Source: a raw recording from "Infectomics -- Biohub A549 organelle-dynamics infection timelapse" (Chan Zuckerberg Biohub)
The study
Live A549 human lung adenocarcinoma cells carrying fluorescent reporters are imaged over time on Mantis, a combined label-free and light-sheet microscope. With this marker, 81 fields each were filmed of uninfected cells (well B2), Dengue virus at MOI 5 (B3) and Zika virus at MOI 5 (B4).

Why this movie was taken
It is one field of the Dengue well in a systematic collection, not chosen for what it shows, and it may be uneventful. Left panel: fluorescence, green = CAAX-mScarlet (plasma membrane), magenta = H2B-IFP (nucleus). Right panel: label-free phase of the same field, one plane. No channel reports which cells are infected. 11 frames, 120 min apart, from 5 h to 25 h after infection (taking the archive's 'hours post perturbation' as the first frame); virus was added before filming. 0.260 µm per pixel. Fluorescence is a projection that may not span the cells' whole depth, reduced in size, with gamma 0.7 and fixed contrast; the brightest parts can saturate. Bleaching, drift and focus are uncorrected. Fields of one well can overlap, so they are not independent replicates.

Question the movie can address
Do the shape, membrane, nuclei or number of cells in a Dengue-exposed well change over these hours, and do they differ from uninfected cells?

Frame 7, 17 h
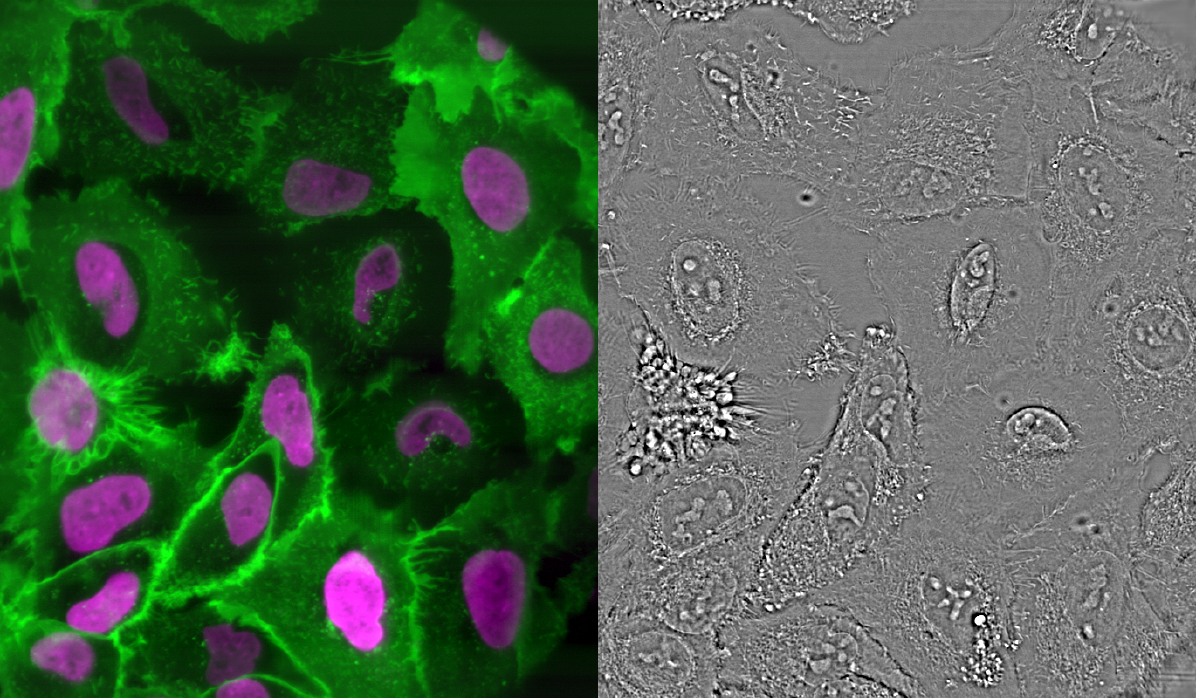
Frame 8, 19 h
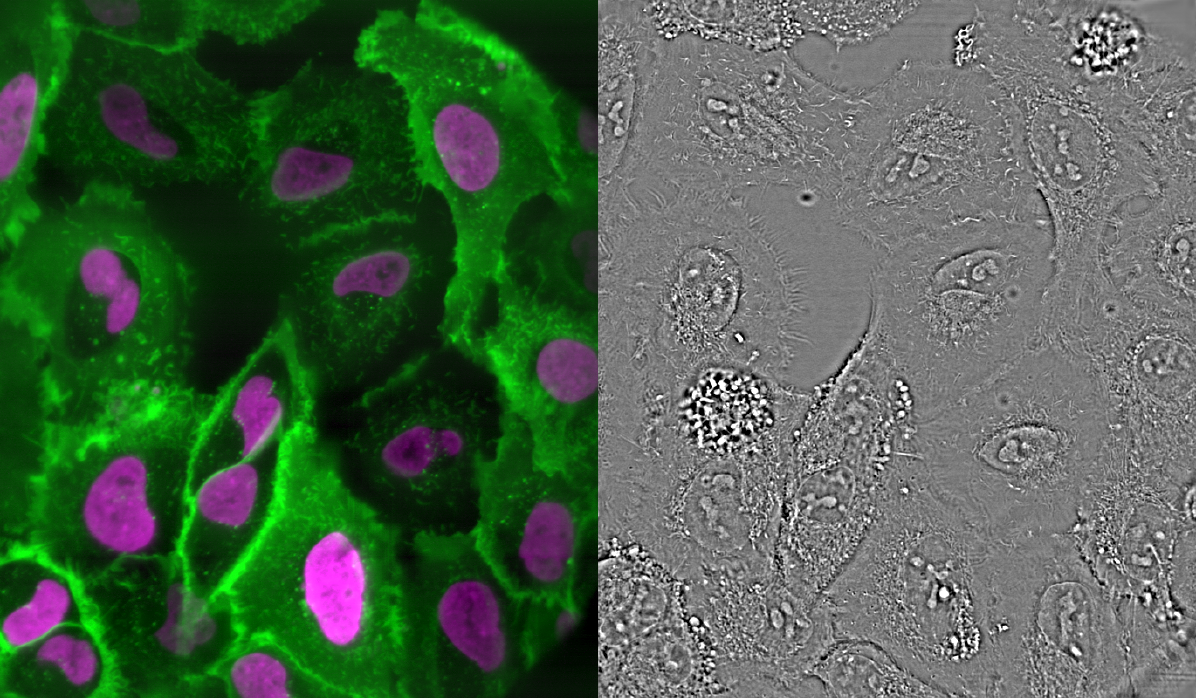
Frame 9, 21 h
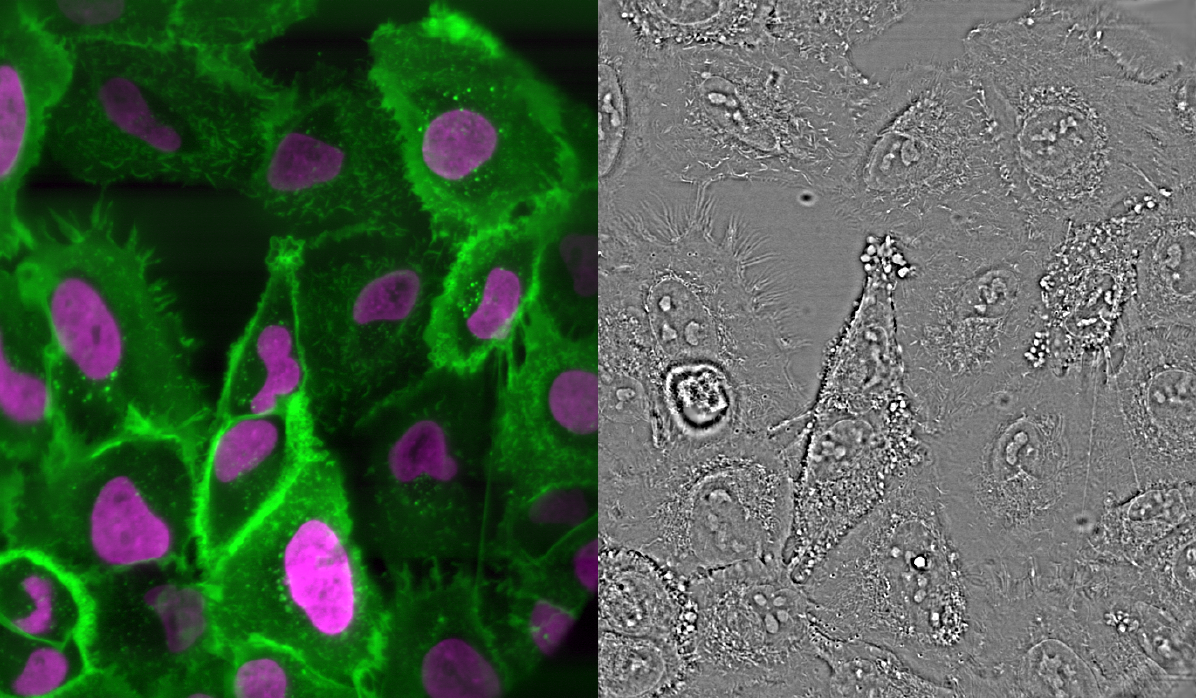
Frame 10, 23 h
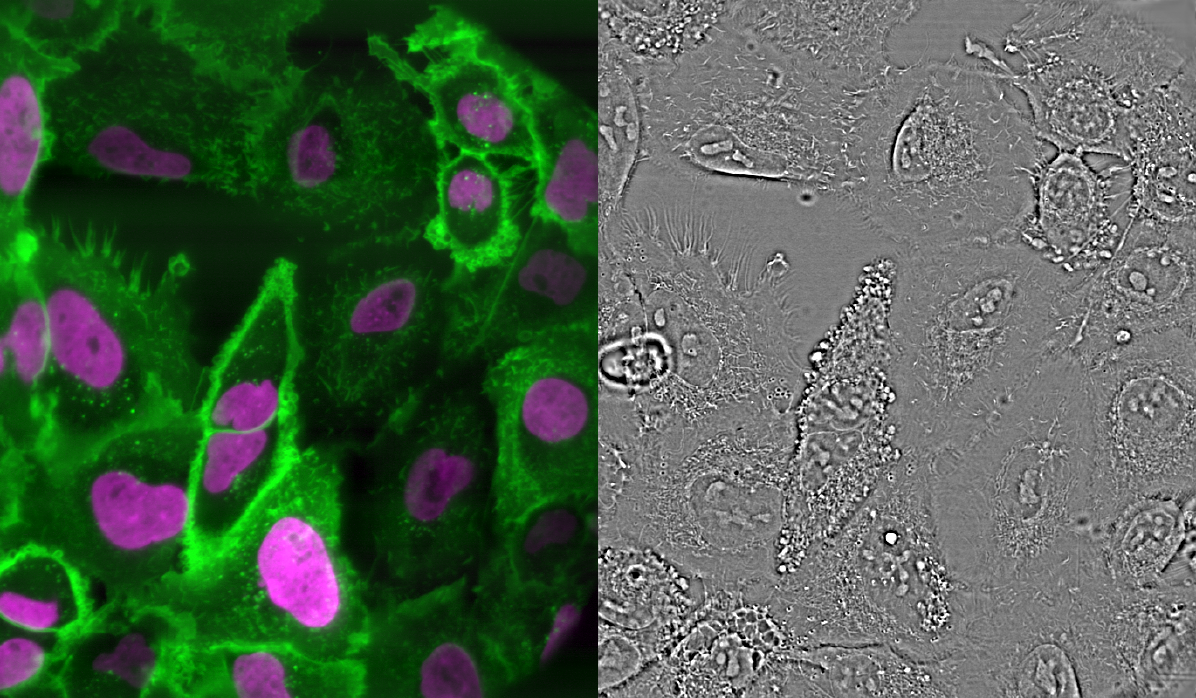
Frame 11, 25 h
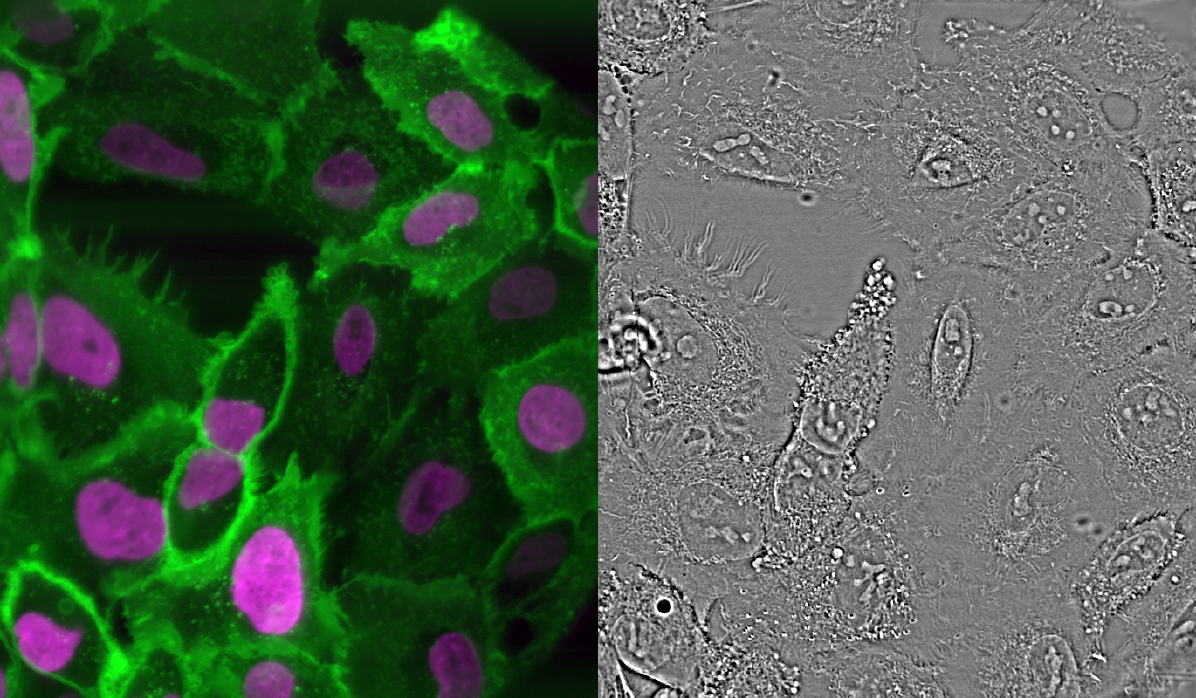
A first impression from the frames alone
Two cells collapse into coarse-blebbed balls in the same two-hour interval. Both cells still have an intact nucleus at 17 h, and both are coarse phase balls with only small H2B spots at 19 h. One then becomes a smooth refractile corpse and the other disappears. The first cell passed through a stage with radiating CAAX fingers and large blebs while its H2B was uncondensed, which gives a possible warning phase. My notes record such balls in two other Dengue fields and in none of three uninfected fields. Dengue-induced A549 death is reported as prominent only later, so this may be its early edge, but two cells may coincide by chance and no marker shows infection.

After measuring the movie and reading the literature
Two dying lung cells in a Dengue-exposed field
In a Dengue-exposed dish, one lung cell clearly died and a second probably did, each turning into a coarsely bubbled ball by 19 h; similar cells were seen in other Dengue fields and in no uninfected field opened, but nothing shows the cells were infected, and the vanished nuclear signal can be a projection effect.

One of the two cells in this Dengue-exposed field certainly dies and the other probably does; nothing shows that Dengue is why. No infection marker or replicate well exists here, so that test cannot be run.

The left cell is flat at 13-15 h. At 17 h it has contracted under coarse blebs with CAAX fingers radiating around it, while its nucleus is large and evenly labelled (H2B sum 2092 against 1933 two hours before). It is a compact ball at 19 h and a refractile corpse from 21 h. The upper-right cell has a normal phase nucleus at 17 h, a coarse ball in its place at 19 h, and nothing at 21 h. It lies where the fluorescence field is cut off, so its identity is inferred and its H2B loss cannot be measured. The left cell started before 17 h and the right one after, so they share a stage at 19 h, not an onset.

The small H2B spots mislead. In an uninfected field a rounded cell with radiating fingers shows only 4% of the H2B found two hours later in two daughter-like nuclei; a dividing cell in a Dengue field shows 15%. Rounded living cells therefore probably rise out of the projected depth, and I do not use H2B loss as evidence of death. I had first called that uninfected cell a death. Fingers are also not specific to dying or to Dengue. Coarse phase blebs and the corpse cannot come from the fluorescence projection.

Late coarse-blebbed events traced from a preceding nucleus number five in three Dengue fields (two here, three in 001007) plus two untraced edge balls, against none in three uninfected fields (303 against 336 nucleus-frames). Five of five gives p=0.024, but without the field that suggested the idea it is three of three, p=0.050, all in one frame of one field with no later frame to confirm death. Field by field it cannot be better than 1 in 10. A corpse-like body with H2B fragments is present in the main field at 5 h, pointing to background death. Two deaths in one interval need no special cause.

Dengue-associated A549 death at this MOI is in print, 16.2% at 48 h, and spikes followed by blebs are described in drug-treated HeLa cells. What remains is a few single-cell images of death-like events at 17-25 h, with the uncondensed warning stage resolved in one of five. A Dengue effect is about even odds. Blind scoring of all fields, tracking each ball to corpse or daughters, would decide whether there is an excess; an infection marker would be needed for cause.

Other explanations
1. Background death unrelated to virus (about 30%). For: corpse-like body at 5 h in the Dengue field; clustering in 001007 at 25 h; a shared field-interval is expected by chance (68% for six events over 15 field-intervals). Against: no late blebbed death in 336 uninfected nucleus-frames.
2. Well or handling effect (about 20%): one well per condition; control received no vehicle; Dengue and control fields differ in density. Not separable.
3. Mitotic rounding mistaken for death. Real hazard: my first reading of uninfected 003002 at 5 h as a death was wrong; two daughter-like nuclei lie there at 7 h. Left cell under 3%: coarse-blebbed, then a corpse, no daughters. Upper-right about 10%: it vanishes at the field edge. The three last-frame 001007 cells have no outcome, though coarse blebs differ from the two smooth dividing cells.
4. Projection depth causing the H2B loss: likely for a large part, in living rounded cells demonstrably up to about 96%. It cannot create the phase blebs or corpse.
5. Infected versus bystander death: undecidable.

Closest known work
Nearest: PMC3817122 (passages opened): A549 with Dengue, sub-G1 death 4.1% at MOI 0.5 and 16.2% at MOI 5, control siRNA, 48 h. Same cell line, nominal MOI and death; differs in bulk 48 h endpoint, no live morphology. Left as new: only single-cell images of death-like events at 17-25 h, cause untested.
PMC12384366 (passages opened): label-free time-lapse of doxorubicin-treated HeLa: spikes, filopodial change, contraction and blebs over 80-180 min. Same kind of morphology without virus.
PMC2045667 (passages opened): A549 with Dengue at MOI 10, stress signalling from 24 h, discusses apoptosis; no single-cell death in the passages read.
PMC5425256 (passages opened): contraction and blebbing as a common viral effect; vaccinia, recoverable and apoptosis-independent.
PMC9640912 (passages opened): live Dengue ER reporter over 24 h; no death passage found with the words searched.
PMC5156923 (abstract only): infected and bystander death with hepatitis C virus; a lead.

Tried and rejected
Rejected on re-check: my reading of the uninfected 003002 cell at 5 h as a death (it appears to have divided), and H2B loss as a death sign. My earlier 'about six' deaths is now 5 traced plus 2 untraced. The earlier whole-movie comparisons with one control death (p 0.06-0.11) rest on that miscount and are dropped.
Also rejected: texture score alone (flags intact control cells); H2B correlation for field overlap (false high values from thin edges). Same-time phase correlation found synthetic 60-120 px overlaps at 1.0 but only 0.10-0.16 between fields, so no overlap was detected; small corner overlaps are untested. Synchrony: two deaths share one of five intervals 20% of the time. A coarse texture at the left edge of 001007 at 23-25 h was not counted.

